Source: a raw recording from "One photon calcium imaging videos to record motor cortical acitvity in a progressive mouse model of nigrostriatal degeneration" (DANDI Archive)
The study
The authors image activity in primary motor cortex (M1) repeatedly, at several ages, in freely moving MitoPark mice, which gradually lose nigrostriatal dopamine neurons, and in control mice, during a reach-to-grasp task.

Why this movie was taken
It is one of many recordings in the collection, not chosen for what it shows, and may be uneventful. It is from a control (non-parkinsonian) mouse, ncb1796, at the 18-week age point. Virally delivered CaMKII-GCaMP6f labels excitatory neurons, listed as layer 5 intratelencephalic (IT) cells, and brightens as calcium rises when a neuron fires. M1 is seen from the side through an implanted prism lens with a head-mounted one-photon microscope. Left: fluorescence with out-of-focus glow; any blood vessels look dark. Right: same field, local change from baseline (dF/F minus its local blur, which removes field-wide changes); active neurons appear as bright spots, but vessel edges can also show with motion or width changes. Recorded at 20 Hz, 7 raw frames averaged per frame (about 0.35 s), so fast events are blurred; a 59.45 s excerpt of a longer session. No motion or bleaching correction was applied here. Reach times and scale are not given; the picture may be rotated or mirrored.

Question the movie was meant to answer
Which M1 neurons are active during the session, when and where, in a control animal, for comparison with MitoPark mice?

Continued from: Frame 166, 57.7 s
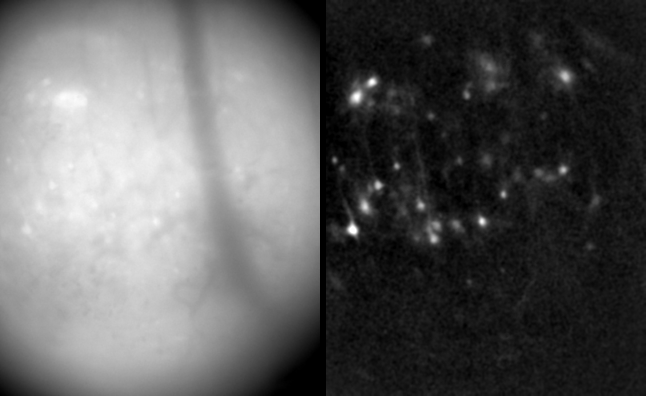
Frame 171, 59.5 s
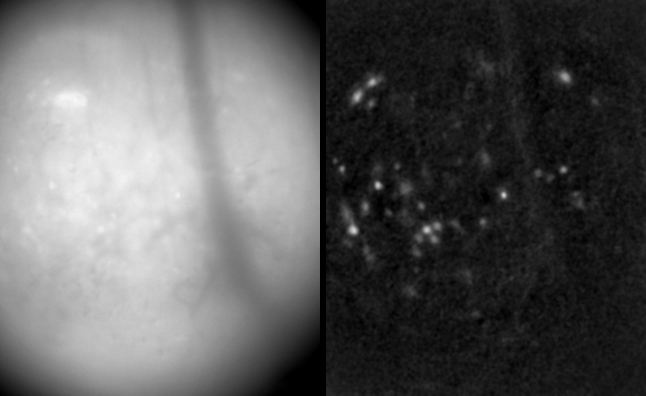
The ensemble peaks at 58.1 to 58.4 s, then winds down almost in parallel, as expected if shared drive ebbs or inhibition grows. Recruitment continues into the peak: four or five packed somata at the band's deep edge brighten together, and a third neuron joins the far-superficial pair. A deeper cell near the band's far margin lights by 58.4 s with a process toward the presumed pia, probably its apical dendrite.

The long strands mostly clear by 58.8 s, while the somata dim in place through 59.5 s, consistent with faster calcium clearance in thin dendrites. Several somata halve within a second, so their firing probably stops rather than tapers. The diffuse patch near the strands fades before they do, which could mean finer distal branches clear first. The larger patch beside the vessel outlasts the strands, so it probably has another source.

A compact soma beside the vessel stays bright relative to its neighbours, and faint deep spots emerge by 59.5 s, so turnover continues. The vessel trace is weak, making movement an unlikely cause of the decline; any link to reaching remains unknown.

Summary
Excitatory neurons in M1 fire when synaptic drive outweighs inhibition; calcium entering during spikes brightens GCaMP6f. Throughout this minute, groups took turns being active, mostly in a mid-depth band, with superficial and occasional deep cells joining. Superficial rows fired near 14.3 and 23.4 s. Broad ensembles were present in the first 4 s and formed near 28.0, 29.7–30.1, 32.2, 52.1–52.5 and 58.1–58.4 s, separated by quiet states (about 9.5, 21, 36.4, 41.6 and 55.6 s, the quietest). At most 32 of 171 sites were active at once, against at most about 25 if each cell's activity is shifted randomly in time, so cells were partly synchronised. From 37.4 to 39.5 s, firing concentrated in a dense cluster at the band's deep edge, which wound down by about 42 s. Signals typically halved in about 1.1 s (usual range 0.6–2.1 s), as in other control mice of the set, so a two-second fade alone does not show tapering spikes; only cells bright for longer probably kept firing. Thin processes, mostly running toward the presumed pia, filled with some somata and usually cleared first, as expected of dendrites. Shared excitation, local inhibition or disinhibition could explain these shifts; the movie cannot separate them. Tissue movement was clearest at 10.1, 19.6, 21.7 and 45.8 s, each a small fraction of a soma's width, and does not explain selective soma changes.

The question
Partly answered. The movie shows where and when individual neurons signalled in this control mouse. Activity was sparse, changing and concentrated in the mid-depth band (0.0, 31.8, 59.5 s), with superficial rows at 14.3 and 23.4 s and a few deep cells at 0.0, 23.8 and 27–32 s. A small core beside the vessel remained visible through movement at 45.8 s. Spots near vessel edges, diffuse patches and faint signals are uncertain. Averaging hides spike timing, and baseline-relative signals miss silent cells and may understate steady firing. Without reach times, activity cannot be tied to movement; without a MitoPark recording, no effect of dopamine loss can be judged.

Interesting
1. The same sites reactivated: one far-superficial site peaked strongly at 5.6, 10.5, 22.0, 38.2, 47.9 and 58.1 s, and about two thirds of sites signalled more than once. Some neurons may join many ensembles. Moderately sure, because one site may hold overlapping cells; test with motion correction, cell extraction and alignment to reaches.

2. Close neighbours at the band's deep edge brightened together (37.4–39.5 and 57.7–59.5 s), but across the minute activity was clearly more similar than chance only between very close sites, one or two soma widths apart, and showed little or no spatial order beyond that. Shared input to immediate neighbours is possible, yet one-photon crosstalk acts over the same distance and could produce it. Two-photon imaging with correlation-versus-distance analysis, then interneuron manipulation, would test it.

3. Deep cells looked elongated across the apical axis (27.6 and 31.8 s), which might suggest horizontal deep-layer neurons. However, cells near the margins are stretched parallel to the edge of the field in general, so lens distortion is the likelier cause. Superficial somata were active too, so labelling may extend beyond layer 5; depth is uncalibrated. Low confidence; histology with layer markers and single-cell reconstruction would test it.

